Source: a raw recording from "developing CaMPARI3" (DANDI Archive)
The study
CaMPARI is a fluorescent calcium sensor that violet light converts permanently from green to red while calcium is high. Its fluorescence also dims reversibly on binding calcium, the opposite sign to GCaMP. To develop CaMPARI3, the authors expressed CaMPARI1 and candidate variants in mice with viral vectors and compared them by two-photon imaging of living visual cortex.

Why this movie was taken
It is one of many such recordings, not chosen for what it shows and possibly uneventful. Mouse phpV15-1 (P60) expresses CaMPARI1 variant 15 after retro-orbital injection of a PHP.N-capsid virus; depth 70 µm by the recording's name, excitation 950 nm. It was recorded during visual stimulation, type and timing not stored. Left: fluorescence (darker when calcium rises). Right: same area, fall below each pixel's 85th percentile in noise units, 1 (black) to 10 (white), so dimming appears white. 150 frames, 0-59.6 s, 0.4 s apart, each averaging 12 raw frames; smoothed in time and space. It is a 172x172 px crop of a 512x512 field, enlarged 2-fold; crop and excerpt were placed using the authors' traces, not at random. Scale unknown. Motion and bleaching uncorrected; flickering mottle is noise, and movement, bleaching, stray light or vessel shadows can also show.

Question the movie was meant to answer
Does the sensor's fluorescence change during visual stimulation, and if so where and when?

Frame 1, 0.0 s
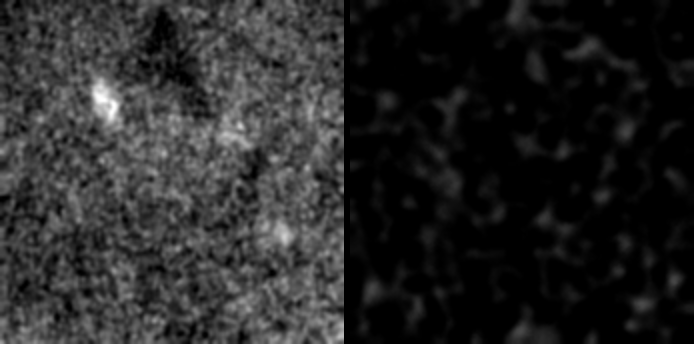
The tissue is superficial visual cortex in a living mouse. At 70 µm (from the recording's name), it is probably layer 1, where apical dendrites of deeper pyramidal cells mix with incoming axons and a few interneurons. The virus reached the brain through the blood, and in other work its PHP.N capsid favours neurons, so most of the CaMPARI signal probably comes from neurites and sparse cell bodies.

Visual drive normally depolarizes these neurons, and calcium enters through voltage-gated channels and NMDA receptors. Calcium then binds the sensor's calmodulin domain and reversibly dims its fluorescence, which recovers as pumps and exchangers clear the ion. The experiment asks whether stimulation drives enough calcium entry for this variant to dim visibly, and where.

For now the tissue looks near its resting, sensor-bright state. Diffuse neuropil labelling fills the field, and two compact bright structures, the stronger beside the dark wedge, are probably somata or thick processes rich in sensor, though autofluorescent deposits are possible. The unlabelled wedge and the gap further along its line are probably a vessel or its shadow. The dimming map holds only faint scattered patches matching no cell, so no calcium rise can be claimed, although weak or sparse activity could hide in the noise.

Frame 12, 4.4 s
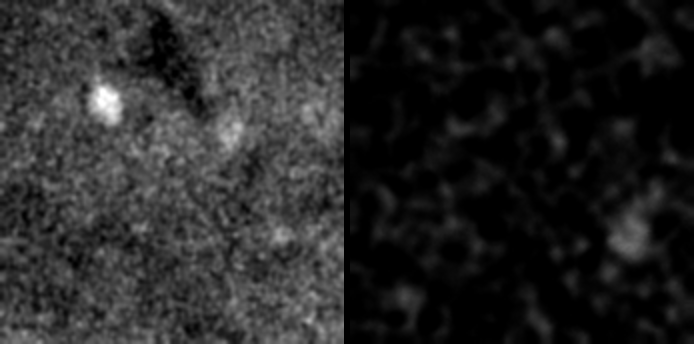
The weaker compact structure, far from the wedge, may be starting a calcium rise. It begins to fade at 4.0 s and by 4.4 s has lost about 40% of its brightness above the surrounding neuropil, clearly more than neuropil patches of that size fluctuate. A dimming patch covers it and the adjoining neuropil. If this is a neuron's soma or thick process, firing or synaptic input could be loading it with calcium and quenching its CaMPARI. Neighbouring neurites rising with it would explain the patch's extra breadth. Weaker patches beside it from 2.4 s are too close to noise to date an earlier onset.

The stronger structure does the opposite, dim at 0.8-1.6 s and brighter by 4.4 s, which rules out a uniform loss of light. A small focal shift remains an alternative, but the tissue stays in register to within a fraction of a cell's width, and the flickering outlines of these small structures are no larger than noise would give. Persistence, then recovery in place, would favour calcium. With stimulus times unknown, nothing yet ties it to vision.

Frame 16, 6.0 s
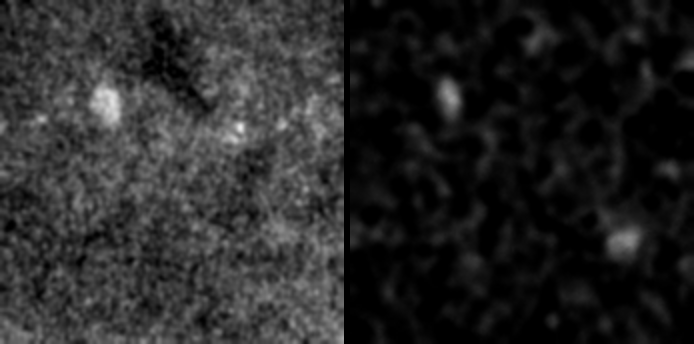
The weaker structure holds its dimming in place for the whole 1.6 s, at about half its earlier brightness above the neuropil, and the patch tightens from a broad area onto the structure itself. That gives the persistence a calcium rise predicts: repeated firing or sustained input could keep calcium entering as fast as pumps clear it, leaving CaMPARI quenched. The narrowing weakens the idea that neighbouring neurites rose with it. Recovery has not been seen, and a lasting focal shift would also persist.

The stronger structure now dims too, faintly at 5.6 s and clearly by 6.0 s, losing about a quarter of its brightness above the neuropil. The loss is weighted to the side away from the wedge, and the whole tissue slides very slightly toward the wedge at 5.6-6.0 s, so displacement probably shapes that margin. So small a slide would hardly dim the body as a whole, and a modest calcium rise in a second cell remains possible. The neuropil also dims weakly across the field through this interval, but far less than either structure.

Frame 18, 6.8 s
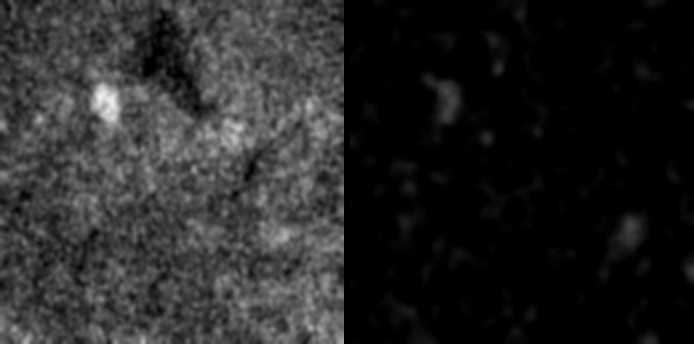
Both compact structures look as if they are partly recovering, but most of the gain is shared with the whole field, so little of it can be credited to calcium clearance. If calcium had loaded the weaker structure, pumps and exchangers would now be extruding it, letting CaMPARI unbind calcium and brighten. Measured against its surroundings, it has regained only a small part of its loss by 6.8 s, and residual dimming stays on it.

The neuropil brightens in every part of the field over the same 0.8 s, and the stronger structure gains little beyond that. Returning light or thinning blood overhead would act this evenly. The stronger structure's remaining dimming hugs the edge away from the wedge, while the tissue is still displaced very slightly toward the wedge, again fitting some displacement there.

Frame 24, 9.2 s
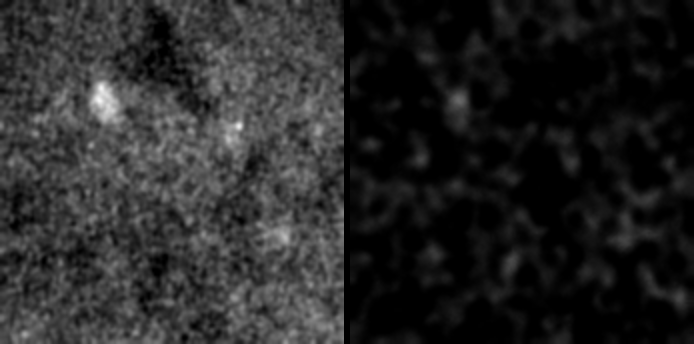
The weaker structure completes its recovery in place by 7.6-8.0 s, back to its earlier brightness above the neuropil, as calcium clearance would predict. Its outline flickers only as much as noise allows, so nothing here shows it moving, and I give calcium moderate weight for the whole 4.0-7.6 s dimming. The final rise, mostly within about 1.2 s, is quick for this sensor: purified CaMPARI1 releases calcium at about 0.29 per second, a time constant near 3.4 s (PMC6202339). This variant in a warm brain may be faster, but a local focal shift is still possible.

From 8.4 s the neuropil dims faintly but widely, having been almost free of dimming at 7.6 s. Shared synaptic input could raise calcium in many neurites together. However, the unlabelled wedge darkens with the neuropil, which points to a shared loss of light or to blood absorption rather than to calcium alone. In other work, drifting gratings lowered the fluorescence of calcium-insensitive GFP in visual cortex through such blood changes (PMC12119086). Both compact structures dim modestly within this, so no cell-specific response stands out.

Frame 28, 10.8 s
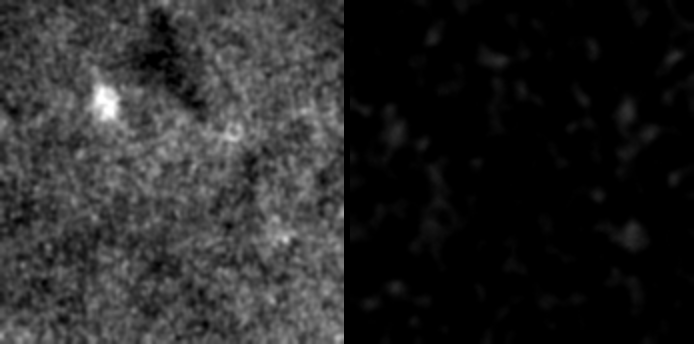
The neuropil is returning to its brighter state, and the field as a whole is regaining brightness with it. The faint, widespread dimming is deepest around 9.6 s, then fades almost everywhere by 10.8 s, about 2 s after it began. Calcium clearance from many neurites after shared input could take that long. The stronger structure also loses its dimming by 10.4 s and becomes bright, and the unlabelled wedge lightens too, so returning light or a fall in blood absorption explains it at least as well.

The weaker structure is the exception: a modest dimming patch persists there throughout and contracts onto it as its surroundings clear. It remains about a fifth below its brightness at 8 s while the field recovers around it. Lingering or renewed calcium in one cell or process would do this. The loss is small and only a little beyond the noise of a structure this faint, so calcium stays possible but unproven.

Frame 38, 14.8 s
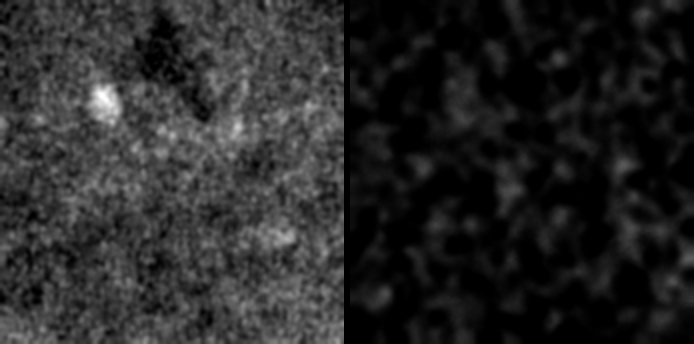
The neuropil swings from its sensor-brightest state so far, at about 12.4 s, into a second strong, widespread dimming. The remaining dimming is almost gone by 12.0-12.8 s, creeps back faintly by 14.0 s, then covers most of the field by 14.8 s. Shared input loading many neurites with calcium could quench CaMPARI this way, and the return about 6 s after the 8.4 s episode could reflect repeated stimulation. Two episodes without stimulus times cannot show that. The unlabelled wedge darkens along with the neuropil, so slow blood-volume oscillations, known in mouse cortex, or a shared change in light fit at least as well.

The weaker structure loses its residual dimming by 12.0 s and is clearly bright at 12.4 s, as calcium clearance would allow, though the whole field brightens as well. By 14.8 s it has faded again, and the stronger structure is down by about a sixth from its 12 s level. Neither stands out within the widespread dimming, so no cell-specific calcium response can be claimed.

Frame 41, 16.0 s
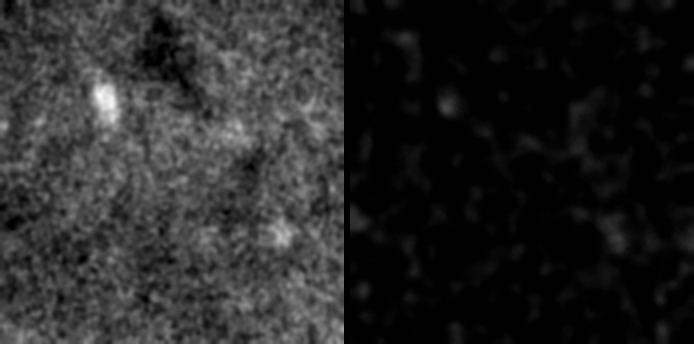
The neuropil returns close to its brighter state, or the field regains light. Its widespread dimming peaks around 15.2 s, weakens by 15.6 s and is nearly gone at 16.0 s, about 2 s after it crept in. Clearance of calcium from many neurites after a brief shared input could give that time course, and the 8.4 s episode lasted about as long. The resemblance modestly strengthens the case for a recurring process, but does not say whether it is neural, vascular or optical.

The weaker structure brightens as the field clears and by 16.0 s is back near its usual level. The stronger one does not: relative to the neuropil it stays about a sixth below its 12 s brightness, with the remaining dimming clearest along its edge away from the wedge. Calcium filling a cell should quench its body rather than one margin, so this is weak evidence of a response. No tissue shift is evident here either, so displacement is equally unproven.

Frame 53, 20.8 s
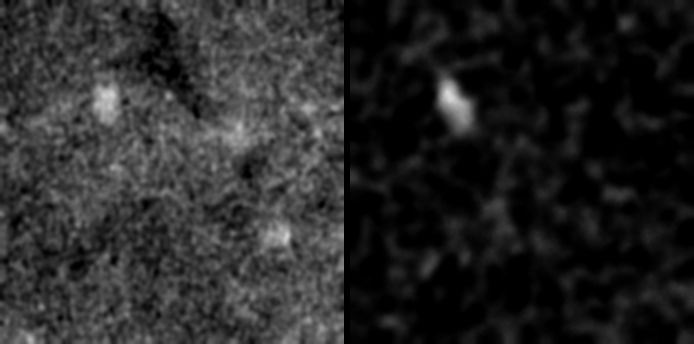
The stronger compact structure gives the best candidate so far for a cell-specific calcium rise. It stays bright through 20.0 s, dims at 20.4 s, and by 20.8 s has lost about a third of its brightness above the neuropil, with strong dimming over its whole body rather than along one margin as at 6.0 and 16.0 s. If this is a neuron's soma or thick process, a burst of firing could admit calcium through voltage-gated channels and quench CaMPARI throughout within 0.8 s. The weaker structure keeps its brightness without matching dimming, so uniform light loss cannot explain it.

A focal shift is the main alternative. The tissue does not slide measurably, and the fine pattern of the surrounding neuropil keeps its contrast, so a shift of the whole plane is unlikely, although local deformation beside a vessel could still act. Sustained dimming in place would favour calcium.

Before this, the neuropil is almost free of dimming at 16.8 s. Only faint, shifting patches follow until a weak, widespread dimming at 20.8 s, much smaller than the structure's. Without stimulus times, neither can be called visual.

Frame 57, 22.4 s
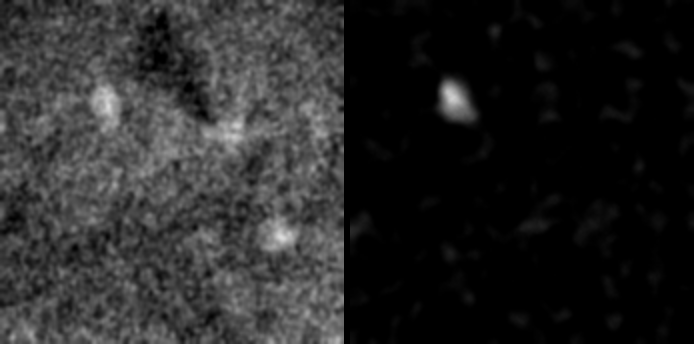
The stronger compact structure strengthens its case for a cell-specific calcium rise. Its dimming reaches the top of the scale at 21.2-21.6 s, with more than two-fifths of its brightness above the neuropil gone. The dimming then appears to ease by 22.4 s, but most of that easing is the whole field regaining brightness: relative to the neuropil, the structure stays near its minimum from 21.2 to 22.4 s. If this is a neuron, continued firing or slow unbinding could have kept its CaMPARI quenched for more than a second, with clearance only just beginning.

The neuropil's weak dimming is nearly gone by 22.0 s, yet this structure remains strongly dimmed, so the response is local and not a loss of light. The weaker structure brightens over the same second. A tilt or local change of depth could push one cell out of the plane and another into it, so movement is not excluded. The surrounding neuropil keeps its fine detail, however, and the dimming stays centred on the body, which favours calcium. Without stimulus times, it cannot be called visual.

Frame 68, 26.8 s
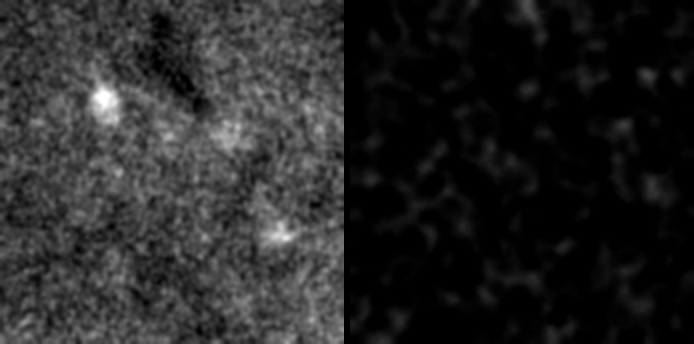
The stronger compact structure completes a recovery shaped like a calcium transient. After dimming within about 1.2 s, it brightens in place and regains its earlier brightness by 25.2-26.0 s, about 4 s after the minimum, with a time constant near 2.4 s. If this is a neuron's soma or thick process, a burst could load it rapidly, while extrusion and slow unbinding draw out the return. Purified CaMPARI1 releases calcium with a time constant near 3.4 s (PMC6202339), so the slowness is in the sensor's known range, though this variant may differ. The weaker structure stays at its brightest and the neuropil nearly free of dimming, so recovering illumination cannot explain this. Because the weaker structure does not fade as the stronger one returns, a simple to-and-fro movement of the plane is also less likely.

At 26.8 s, faint dimming spreads through the neuropil but spares this now-bright structure. Such episodes began near 8.4, 14-15 and 20.8 s, so a roughly 6 s spacing appears. Repeated visual drive would fit, but so would stray screen light or vascular oscillation. The structure's single strong response began with only one of these episodes.

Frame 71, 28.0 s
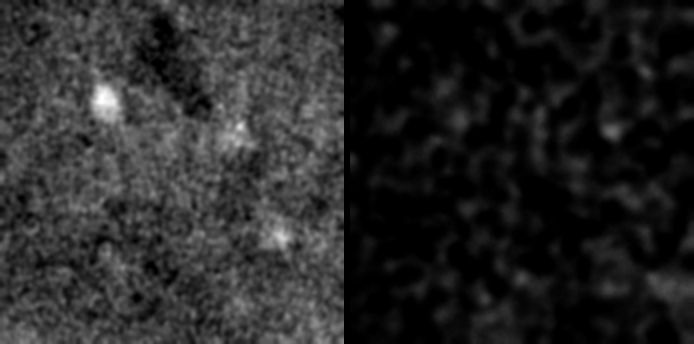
The neuropil's faint dimming from 26.8 s persists and thickens into a denser mesh by 27.6-28.0 s, so it outlasts frame-to-frame flicker. Shared synaptic input could be admitting modest calcium into many dendrites and axons, quenching a little CaMPARI in each. The signal stays low on the scale, and slow changes in blood volume or light could do the same, so this supports the roughly 6 s recurrence without identifying its cause.

Beyond the weaker structure, one broad neuropil region dims slightly more than its surroundings, emerging by 27.2 s and holding through 28.0 s. Locally active neurites could explain it, but no cell or process is resolved there.

The stronger structure stays bright, with only faint dimming at its margin, so its calcium-like event has not repeated with this episode. The weaker one fades by about a fifth relative to the neuropil by 28.0 s, coming down from its brightest spell. The dimming map barely registers this because the structure is only returning to its usual level, so a slight rise in calcium or a small change of depth would both fit.

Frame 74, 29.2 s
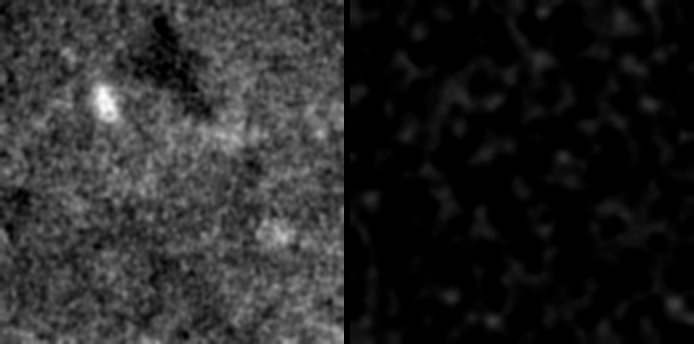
The neuropil is returning toward its brighter state, or the field is regaining light. Its mesh of weak dimming thins from 28.4 s and is down to faint scattered patches by 29.2 s, about 2.5 s after it appeared. Pumps and exchangers clearing calcium from many neurites after brief shared input could produce this, and the earlier episodes lasted similarly long. The repeated duration strengthens the case for one recurring process, but blood-volume swings or stray light would also repeat.

The broad region beyond the weaker structure contracts at 28.4 s and disappears by 29.2 s along with the rest. Because it has no clearly separate time course, I now give less weight to locally active neurites there.

The stronger structure stays bright and shows no second calcium-like event. The weaker one dims modestly at 28.4-28.8 s, about a third below its brightest spell, then starts to recover by 29.2 s. This is slight compared with its 4.4-6.4 s dimming and runs with the end of the field's episode, so it is weak evidence for calcium.

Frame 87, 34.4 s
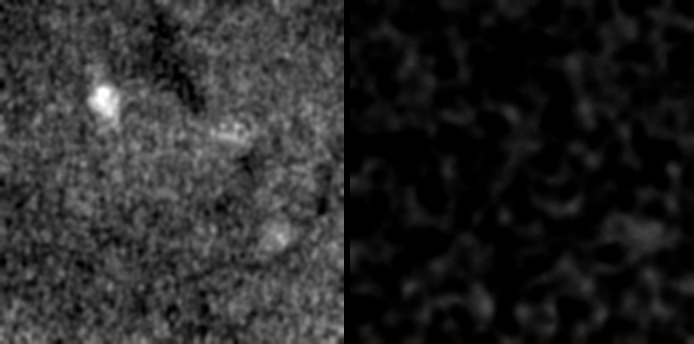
The neuropil passes through two weak, widespread dimmings in 5 s. Its residual mottle is almost gone at 30.0-30.4 s, returns across the field to a trough at 31.2-31.6 s, clears by 32.8 s, then thickens again by 33.6-34.4 s. Shared input could be admitting a little calcium into many neurites each time. The first of these is about as deep as earlier episodes and comes only about 4 s after the last, so the rhythm is less regular than I suggested, which is weaker evidence for repeated visual drive.

The stronger structure dims with the first one, losing about a fifth of its brightness above the neuropil at 31.2-31.6 s and regaining it by 32.4 s. That is far smaller and briefer than its 20.8 s event, so at most a modest calcium rise. It stays bright through the second.

The weaker structure is bright at 32.8 s and about a third dimmer, relative to the neuropil, by 34.0-34.4 s, with the densest dimming against its outer flank. Calcium in the cell and nearby neurites could do this. A thin dark arc along that flank, perhaps a capillary, makes a vessel shadow an alternative.

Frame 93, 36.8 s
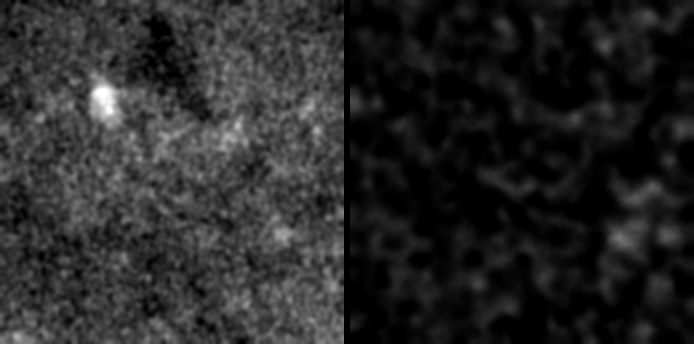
The weaker structure may be starting another calcium rise. By 36.8 s it has faded to a faint spot, losing about a quarter of its brightness above the neuropil within 0.8 s, with modest dimming over it and the neuropil beside it. The pattern resembles the 4.4 s episode at smaller size. Calcium entering a cell or process together with nearby neurites could quench CaMPARI this way. Its body dims without a measurable slide of the tissue at that moment, and the surrounding detail keeps its contrast, so movement is not shown, although a local change of depth could still contribute.

The neuropil only partly recovers from the 34.4 s dimming by 35.6 s, then dims again to a trough at 36.8 s, only 2-3 s after the last episode began. This early return further weakens the roughly 6 s rhythm. The flank dimming thins while the field clears, then reappears with the structure's own fading.

The stronger structure stays bright, so its calcium-like event has not repeated.

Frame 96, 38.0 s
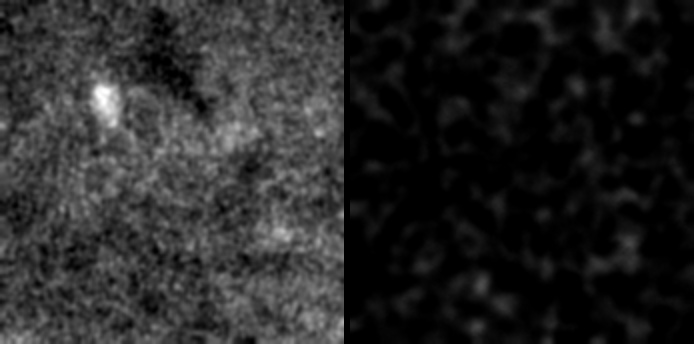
The weaker structure's possible calcium rise subsides within about a second. Its dimming holds at 37.2 s, weakens at 37.6 s and has largely left its body by 38.0 s as the structure regains its earlier level. Pumps and exchangers clearing calcium, so that CaMPARI unbinds it, could act this fast if this variant releases calcium faster than CaMPARI1 (time constant near 3.4 s in purified protein, PMC6202339). The speed and small size make the case weaker than for a slow transient. A little dimming remains on its flank, where a thin dark band may be a capillary shadow or noise. A local change of depth is an alternative, though none is shown.

The neuropil recovers sooner, losing most of its weak dimming by 37.2-37.6 s, with faint mottle beginning to return at 38.0 s. The weaker structure's dimming thus briefly outlasts the field's, so light loss alone did not cause it.

The stronger structure stays bright without dimming over its body, leaving its 20.8 s event unrepeated.

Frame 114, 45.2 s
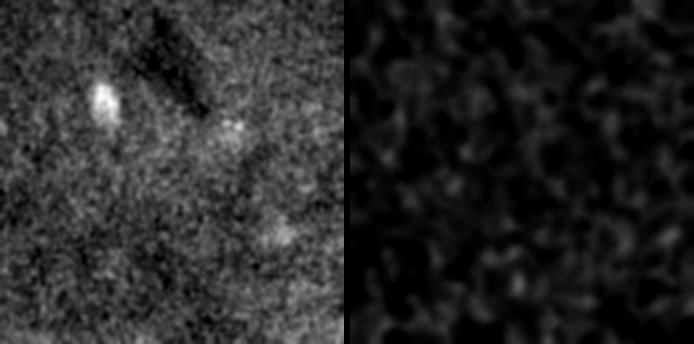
The neuropil goes through another short dimming and then a long one. It dims across the field at 38.4-38.8 s, clears by 40 s, is nearly free of dimming at 41.2-41.6 s, then dims again from 42.4 s and stays low, unevenly, through 45.2 s. Shared input could be admitting a little calcium into many neurites, but the unlabelled wedge darkens as well, and blood volume or light could swing this way. Onsets about 2 s and then 4 s apart do not restore a clear rhythm.

The stronger structure loses about a fifth of its brightness above the neuropil at 43.2-44.0 s, with two modest dimming patches at its margins, and regains most of it by 45.2 s. Its body dims somewhat as a whole, so this could be a small calcium rise, but a brief change of depth fits as well. It is less than half the size of the 20.8 s event.

The weaker structure loses its residual dimming and brightens by 41.6 s, then fades slightly without clear quenching.

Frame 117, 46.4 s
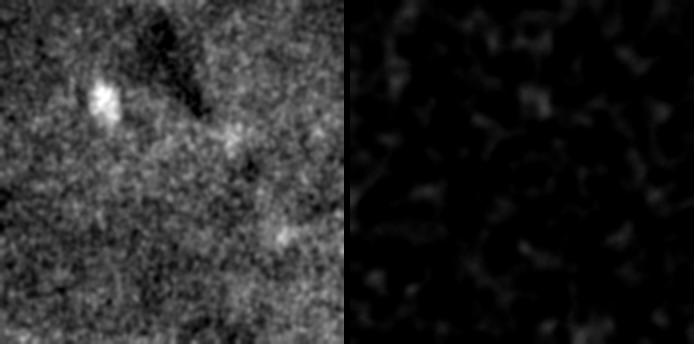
The neuropil returns close to its brighter state, or the field regains light. Its weak dimming persists through 45.6 s, falls sharply by 46.0 s and is down to faint scraps at 46.4 s. Synchronous calcium clearance from many neurites could do this, but so could a swing in blood volume or stray light. Dating from 42.4 s, the episode lasted more than 3 s, somewhat longer than the earlier ones, so duration is also less regular than I suggested.

The weaker structure keeps a faint dimming patch as the field clears. The patch is no stronger than others in the mottle, and the structure's brightness above the neuropil hardly changes, so there is no sign of calcium lingering there.

The stronger structure stays bright without dimming, having recovered from its small dip at 44 s, so its 20.8 s calcium-like event remains unrepeated.

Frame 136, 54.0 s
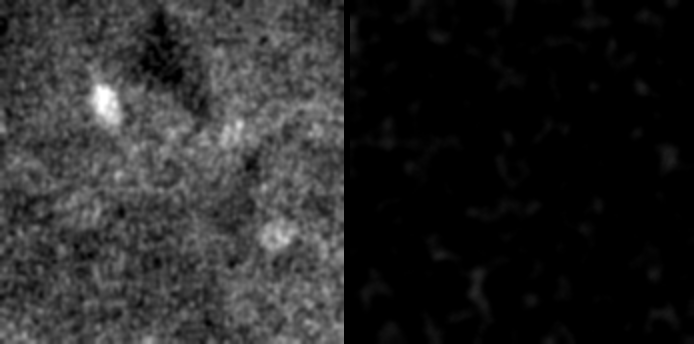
The neuropil passes through two more widespread dimmings and settles close to its brighter state. A weak mesh covers the field at 47.2-47.6 s, thins by 48.4-48.8 s and returns at 49.2-50.4 s; both are about as deep as the 9.6 s episode. From 51.6 to 54.0 s, only scraps remain. Brief shared input could load neurites with a little calcium, but blood volume or light could swing the same way, and the 2-3 s spacing again argues against a regular visual rhythm. So little dimming this late means bleaching has not steadily eroded the CaMPARI signal.

The weaker structure brightens abruptly between 51.2 and 52.0 s, by about two-fifths above the neuropil, then settles partway back by 53.2 s. Falling calcium could brighten its CaMPARI, and a change of depth bringing more of the cell into the plane would do the same. No change of outline clearly separates the two.

The stronger structure is brighter here than earlier in the movie, so its 20.8 s calcium-like event remains unrepeated.

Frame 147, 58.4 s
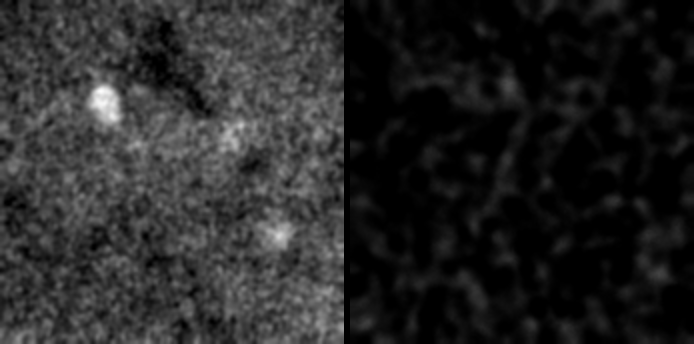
The neuropil goes through another weak, shared dimming, about as deep as the smaller early ones. A mesh builds from 54.8 s, covers the field at 55.6-56.8 s, thins by 57.6 s and returns by 58.4 s. Brief synaptic input could admit a little calcium into many neurites, but blood volume or light could do the same, and the quick return again fits no steady visual rhythm.

By 58.4 s a faint, thin strand of dimming seems to run from near the wedge away through the neuropil, with fragments at 57.6 s. A calcium-loaded dendrite or axon would look like this, but the mottle contains equally line-like stretches at many other times, so chance alignment is the likeliest reading.

The stronger structure stays bright, so its 20.8 s event has not repeated. The weaker one fades by about a fifth relative to the neuropil between 55 and 56.8 s, together with the field, and partly recovers by 57.6 s. This is too slight for a calcium response to be claimed.

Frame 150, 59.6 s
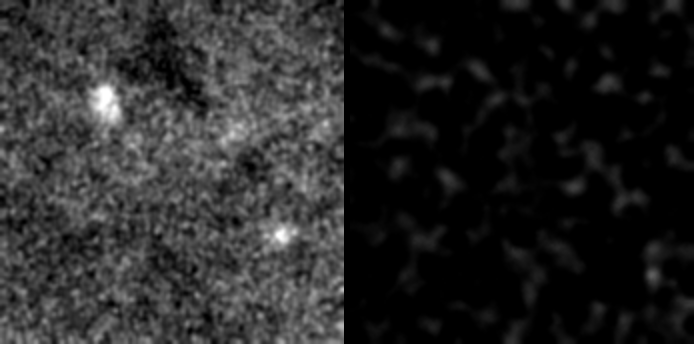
The neuropil ends the recording moving back toward its brighter state, or regaining light. Its weak dimming persists at 58.8 s, then breaks into scattered scraps by 59.2-59.6 s. The thin strand running from the wedge fragments at 58.8 s and is gone by 59.6 s. Clearance from a dendrite or axon could be that quick, but so faint and brief a line, never matched by a labelled process, is better read as chance mottle.

The weaker structure brightens to a compact spot, among its brightest moments, while a small dimming patch stays beside it rather than on it. Falling calcium or a small change of depth could each brighten it, and the last frame is noisier than the rest, so neither can be chosen.

The stronger structure stays bright, so its whole-body dimming at 20.4-22.4 s, with recovery over about 4 s, occurs once at that size in the minute. It remains the best calcium candidate, with the weaker structure's 4.0-7.6 s dimming second. Local movement is not excluded for either. The neuropil's shared dimmings are weak, irregular and seen in the unlabelled wedge too, and without stimulus times nothing here can be called visual.

